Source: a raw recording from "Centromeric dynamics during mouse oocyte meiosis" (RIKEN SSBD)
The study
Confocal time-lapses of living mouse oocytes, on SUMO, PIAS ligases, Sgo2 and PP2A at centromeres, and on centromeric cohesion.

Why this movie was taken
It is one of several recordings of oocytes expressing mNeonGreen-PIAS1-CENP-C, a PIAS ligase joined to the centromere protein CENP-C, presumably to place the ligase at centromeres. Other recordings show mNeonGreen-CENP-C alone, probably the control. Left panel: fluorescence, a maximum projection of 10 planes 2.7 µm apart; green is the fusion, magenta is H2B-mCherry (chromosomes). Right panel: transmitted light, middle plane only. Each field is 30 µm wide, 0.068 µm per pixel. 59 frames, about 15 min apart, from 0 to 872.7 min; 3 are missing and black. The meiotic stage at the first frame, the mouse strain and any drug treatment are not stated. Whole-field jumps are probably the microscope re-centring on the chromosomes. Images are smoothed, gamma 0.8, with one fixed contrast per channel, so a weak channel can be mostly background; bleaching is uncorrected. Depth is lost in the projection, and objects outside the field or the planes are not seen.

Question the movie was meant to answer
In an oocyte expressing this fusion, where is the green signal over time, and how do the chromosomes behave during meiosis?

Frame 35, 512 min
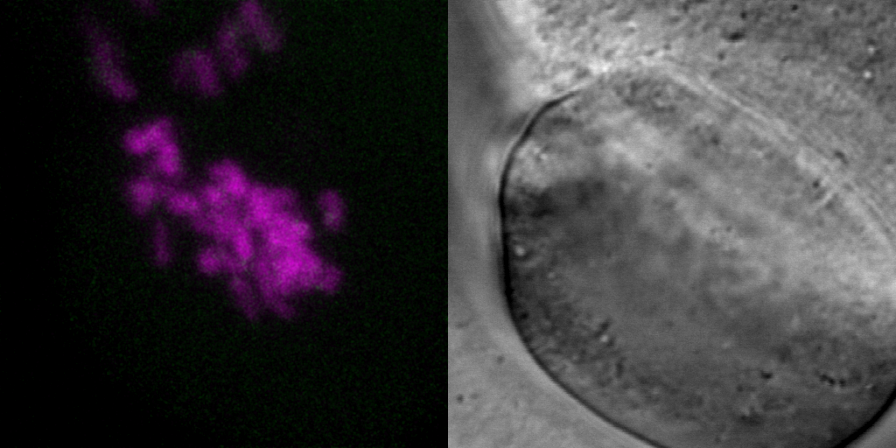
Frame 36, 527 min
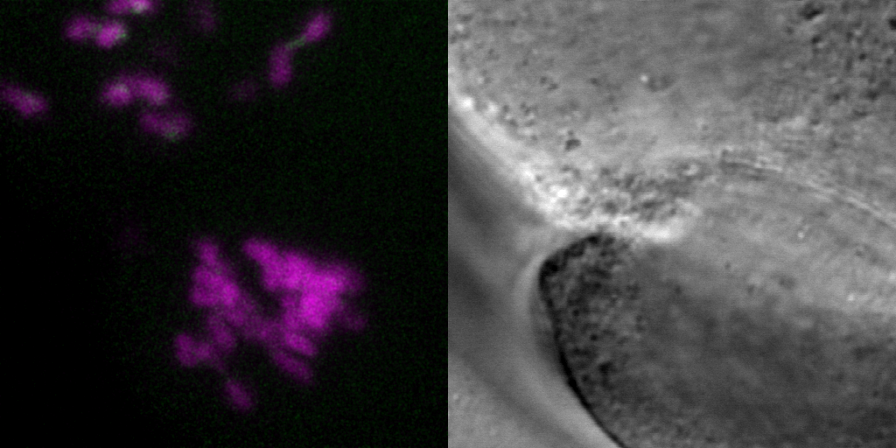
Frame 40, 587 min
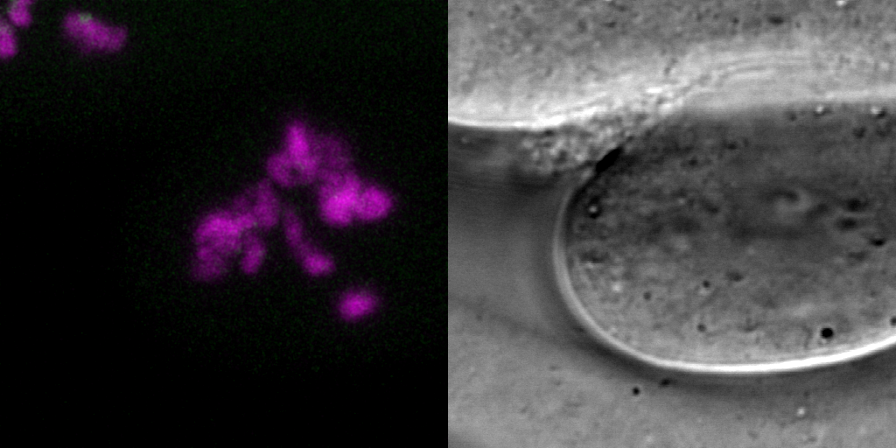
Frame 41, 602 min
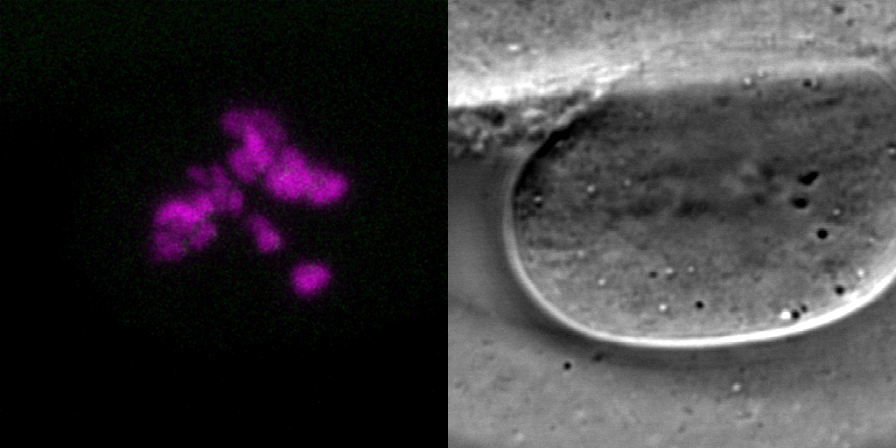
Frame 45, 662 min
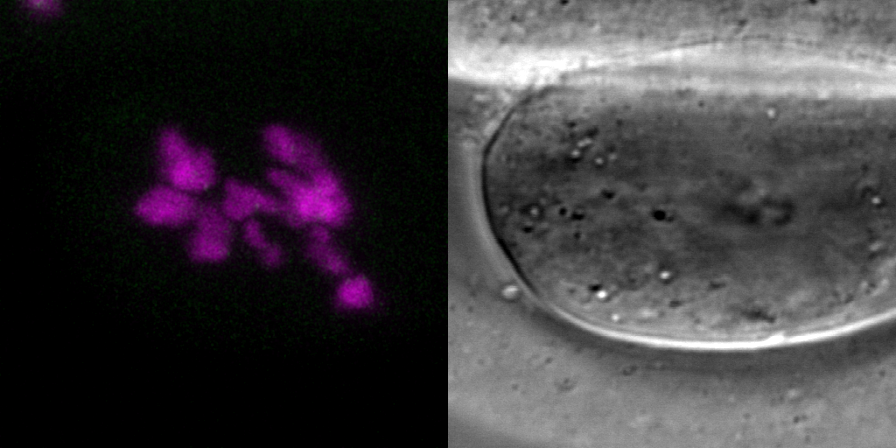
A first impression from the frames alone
The oocyte's chromosomes scatter soon after anaphase I and form no visible metaphase II plate. Seen: one compact set (436-481 min) loosens into separate lobed bodies by 497 min. Chromosomes later in view stay isolated, up to about 15 µm apart at 843 min, with no plate in the field. Known: mouse oocytes normally regather their chromosomes onto a metaphase II spindle after the first division. My earlier comparison found scatter in two other fusion oocytes but not in three CENP-C-only oocytes. Inference: centromeric PIAS1 may weaken centromeric cohesion or kinetochore attachment, or impair meiosis II spindle rebuilding. Most of the complement leaves the field, so a plate elsewhere is not excluded.

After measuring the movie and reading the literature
Egg chromosomes scatter briefly after the first division
In three of four mouse eggs carrying a SUMO ligase joined to a centromere protein, and in neither of two control eggs to the same degree, the chromosomes kept in the egg drifted widely apart after the first division, but in one of those three most gathered again, so a lasting failure to line up is not shown and the cause is untested.

What is not shown comes first. A lasting failure to form a metaphase II plate would need the whole oocyte in view, and in this movie the camera follows the polar body from about 550 min, leaving one to four oocyte pieces in the field. It is shown in none of four fusion oocytes. The cause is also untested: there is no tubulin marker, chromosome spread or ligase-dead fusion, and the one test I could run for single chromatids does not decide.

What is seen is a scatter of the chromosomes kept in the oocyte. Here the set is one mass of about 11.5 µm after anaphase I at 421 min. At 497 min it is five pieces over 23 µm, and at 527 min six over 22 µm, some cut by the field edge. Projection can only shorten distances and field jumps cannot move pieces apart, so neither makes this, though both can hide a plate.

Three of four fusion oocytes scatter at 75-90 min after anaphase (main, L5, L6); L25 only loosens. L6 is the most telling: 11 pieces over 30.5 µm, then most regathered into an 11.6 µm group, later plate-like with a stray. L25 also ends with a compact plate-like group, probably in the oocyte.

Neither of two controls stays scattered, but the contrast is not clean. L18 opens at the same time and for one frame spans 23.2 µm, as far as the main movie, with a larger hull; what differs is that 88% of its signal stays in one piece. It also divided about 190 min later than the fusion oocytes of its day, and many L2 frames are missing. I put a real effect of the fusion at about 55%, for these oocytes only.

For single chromatids I compared isolated pieces with one twentieth of the compact set. Most are near one dyad or more; a few are near half (0.34 and 0.38 here, 0.50-0.61 in L6), and overlap in the reference may inflate all ratios. Half-sized pieces also appear at anaphase and in the control. By eye, several L6 pieces are two-lobed rods with central green, as joined sisters would be. Cohesion loss and poor attachment stay about equally likely.

The source is almost certainly Ding et al. 2018, on SUMO and centromeric cohesion through this transition; I could not open it. The nearest paper opened, PMC12436617, says that SUMO and PIAS are required to keep cohesin after anaphase I. Scatter in this experiment is therefore probably expected; only the reversal in one oocyte may be new.

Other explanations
1. Normal opening at early meiosis II, no fusion effect. For: L18 frame 48, 23.2 µm and hull 175 µm2, 13.6 µm by frame 50. Against: 88% of its signal in one piece, against 11 pieces over 30.5 µm in L6. About 30%.
2. Poor attachment or slow spindle rebuilding with sisters still joined. For: two-lobed rods with central green in L6; most bodies regather. Against: no tubulin; a few half-sized pieces. About 30%.
3. Early loss of centromeric cohesion. For: subject of the probable source; a few pieces at 0.34-0.61 of a dyad. Against: such pieces also at anaphase and in the control; two-lobed rods; regathering. About 30%.
4. Expression level, light damage or oocyte quality. Green cannot be compared across movies. About 10%.
5. Imaging artefact. Field jumps cannot move pieces apart relative to one another, and maximum projection can only shorten distances, so neither makes the scatter; both can hide a plate, merge pieces or overlay polar body on oocyte. The 15-20 min interval and the black frames can hide or shorten a spread in the controls. Contrast set per movie and a fixed threshold affect piece counts.

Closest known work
Nearest opened: PMC12436617 (passages read). Same: mouse oocytes, meiosis I-II transition, cohesin maintenance; it says, citing Ding 2018, that the SUMO pathway and PIAS are required for pericentromeric cohesin after anaphase I. Differs: its own perturbation is separase inhibition, assessed as single chromatids. Left as possibly new: the reversal of the scatter in one oocyte (L6).
PMC8629431 (opened, passages): removing centromeric REC8 gives single chromatids after meiosis I in live mouse oocytes; different cause, and shown at chromatid level.
PMC11496499 (opened, passages): Aurora B SUMO-site mutants disturb spindle and alignment in mouse oocytes; supports the attachment rival, but in meiosis I.
PMC9194678 (opened, passages): SUMO and PML in mouse oocytes; cites Ding 2018, no scatter in the passages read.
Ding et al. 2018: not opened; probable source.
PMC4536785 (abstract only): plant pans1 mutants lose centromere cohesion in interkinesis.

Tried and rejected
H2B dosage of isolated pieces against one twentieth of the compact set: run as the missing test for single chromatids; does not discriminate, since half-sized pieces occur at anaphase and in a control, and late pieces brighten above 2.
My earlier statement that no halving is seen: withdrawn after a check.
Peak counts as chromosome counts: fluctuate (8-31, and up to 58 in the noisier control), unusable.
Whole-frame piece counts: mix polar body and oocyte, replaced by hand-selected regions; the selection was not blind.
Extent or hull alone: does not separate main from L18. 
L5 after frame 37: oocyte set at the field edge, not judged.
L25: no transmitted light, so the late group is probably, not certainly, the oocyte's; its frame 44 shows a stray.

